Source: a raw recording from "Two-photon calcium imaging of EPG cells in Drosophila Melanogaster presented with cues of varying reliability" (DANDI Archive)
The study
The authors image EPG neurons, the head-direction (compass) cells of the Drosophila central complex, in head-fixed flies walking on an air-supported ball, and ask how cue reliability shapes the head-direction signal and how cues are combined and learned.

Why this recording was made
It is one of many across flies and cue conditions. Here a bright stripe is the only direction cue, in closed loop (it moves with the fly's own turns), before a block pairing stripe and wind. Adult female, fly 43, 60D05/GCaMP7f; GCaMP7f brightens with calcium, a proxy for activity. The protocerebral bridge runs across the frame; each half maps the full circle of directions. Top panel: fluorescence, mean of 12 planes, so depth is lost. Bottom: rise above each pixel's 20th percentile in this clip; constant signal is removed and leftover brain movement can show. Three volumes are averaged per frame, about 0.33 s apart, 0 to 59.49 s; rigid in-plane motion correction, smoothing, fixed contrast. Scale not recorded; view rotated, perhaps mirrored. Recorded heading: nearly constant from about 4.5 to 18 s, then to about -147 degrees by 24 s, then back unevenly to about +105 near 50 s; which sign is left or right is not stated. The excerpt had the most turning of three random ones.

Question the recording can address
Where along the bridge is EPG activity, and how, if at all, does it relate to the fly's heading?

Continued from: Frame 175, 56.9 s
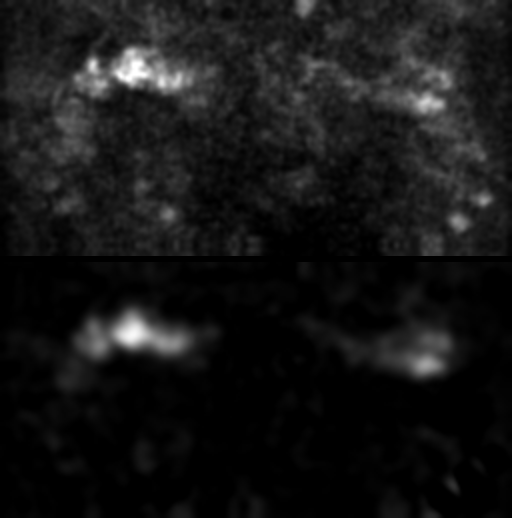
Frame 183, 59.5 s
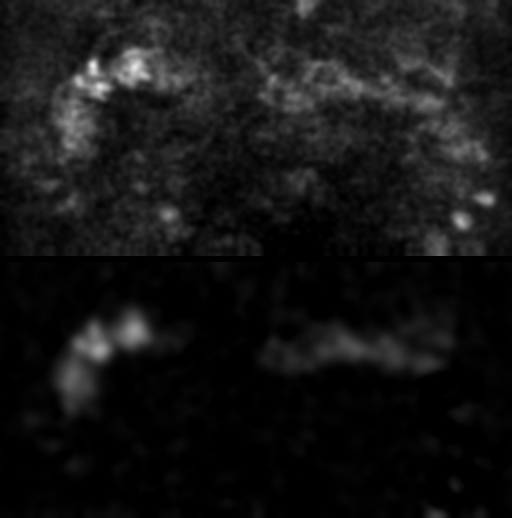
The EPG bump hesitates, then turns forward again, undoing the retreat seen at 56.9 s. Until 58.2 s its position changes little, with a slight rock, while its peaks dim. From 58.5 s, in the half that was weaker at the start, the inward neighbour of the peak drains. The outward neighbour then rises to match the fading peak, and the site beyond it is distinct by 59.2 s. In the other half, the sharp outer zone dissolves into a low chain reaching almost to the midline.

Renewed turn signals and the moving stripe probably drive this: recorded heading rises from 68 degrees at 57.0 s to 81 at 58.5 s, where the record ends, so the last step cannot be checked. The broad chain again appears as the bump advances, strengthening the link between profile and active glomeruli. The main putative cell bodies stay bright, so focus loss is unlikely.

Over the recording, paired zones moved as one bump's two copies, and from 18 s both the main journeys and the late swings followed recorded heading. The gain was near one, but the offset was not constant: it changed early, at 2.0-4.5 s, and again crept upward after about 48 s.

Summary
EPG neurons encode heading as a bump of activity. From other work, recurrent excitation and inhibition sustain it, self-motion signals shift it and landmarks anchor it. Each bridge half carries a copy of the circle, and throughout this movie activity moved in both halves together.

At 0 s the bump spanned the wrap point, active at the midline and the outer ends. It stepped away at 2.0-2.9 s by more than the fly turned, then stayed near one place, weakening and broadening from about 6.5 s and sharpening by 18.0 s. At 20.3-22.9 s it crossed the wrap point in the opposite direction. After about 26.5 s it reversed, recrossed by 36.9 s and travelled on through each half in uneven steps. From 47 to 59.5 s it moved back and forth over a limited range, ending well into the circle with a low chain of activity in one half.

Turn signals and the moving stripe probably drove these shifts. Recorded heading shows the turns, but neither drive was measured in the frames.

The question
EPG activity usually lies in one zone per bridge half, or near the midline and at both outer ends when the bump spans the wrap point (0 and 21.2 s). It follows heading well. From 18 s bump position and heading, sampled every 1.5 s, correlate at about 0.98, and the bump moves about 1.2 degrees per degree of turn, if each half spans 360 degrees evenly. Every sampled heading change above 10 degrees was matched in sign, including the late swings: 105 to 74 degrees as the bump retreated by 52.0 s, and 107 to 68 as it retreated by 56.9 s. No lag is evident, though 1.5 s sampling is coarse.

The offset is not constant. Between 2.0 and 4.6 s the bump moved about 85 degrees while heading rose by about 20, and the pattern seen at 0 s, heading 0, returned at 34.0 s with heading near -70. From 18 to 46.5 s the offset stayed within about 30 degrees; it then crept upward, partly perhaps because glomeruli are unevenly spaced. With no cue change, the movie cannot separate stripe from self-motion control.

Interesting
1. The bump weakened and broadened at about 6.5-16.7 s while heading stayed at 22-23 degrees, then sharpened just before the turn. In this fly's wind-only recording the zones also nearly vanished during steady heading and flared with the next turn. Walking or arousal may set bump amplitude separately from direction. The change is clear, but the cause is a guess. Test it by regressing amplitude and width on walking speed across flies.

2. The two copies differ in shape, and the difference depends on position. One half is strong at its outer end (36.9 s) but becomes a low chain when the other half's arch is active (59.5 s). Uneven labelling, imaged depth or real differences between EPG cells could explain this. The pattern recurs, so I am fairly confident of it, but not of its cause. Test it with a calcium-independent red marker, separate planes and repeated passes.

3. The early step at 2.0-2.9 s outran the turn about threefold. The stripe may have pulled a drifted bump to its learned place, since later passes keep a more stable offset. I am fairly sure of the mismatch, less of the cause, because one event is few. Test it by looking for such jumps after the stripe appears or moves, and in darkness.

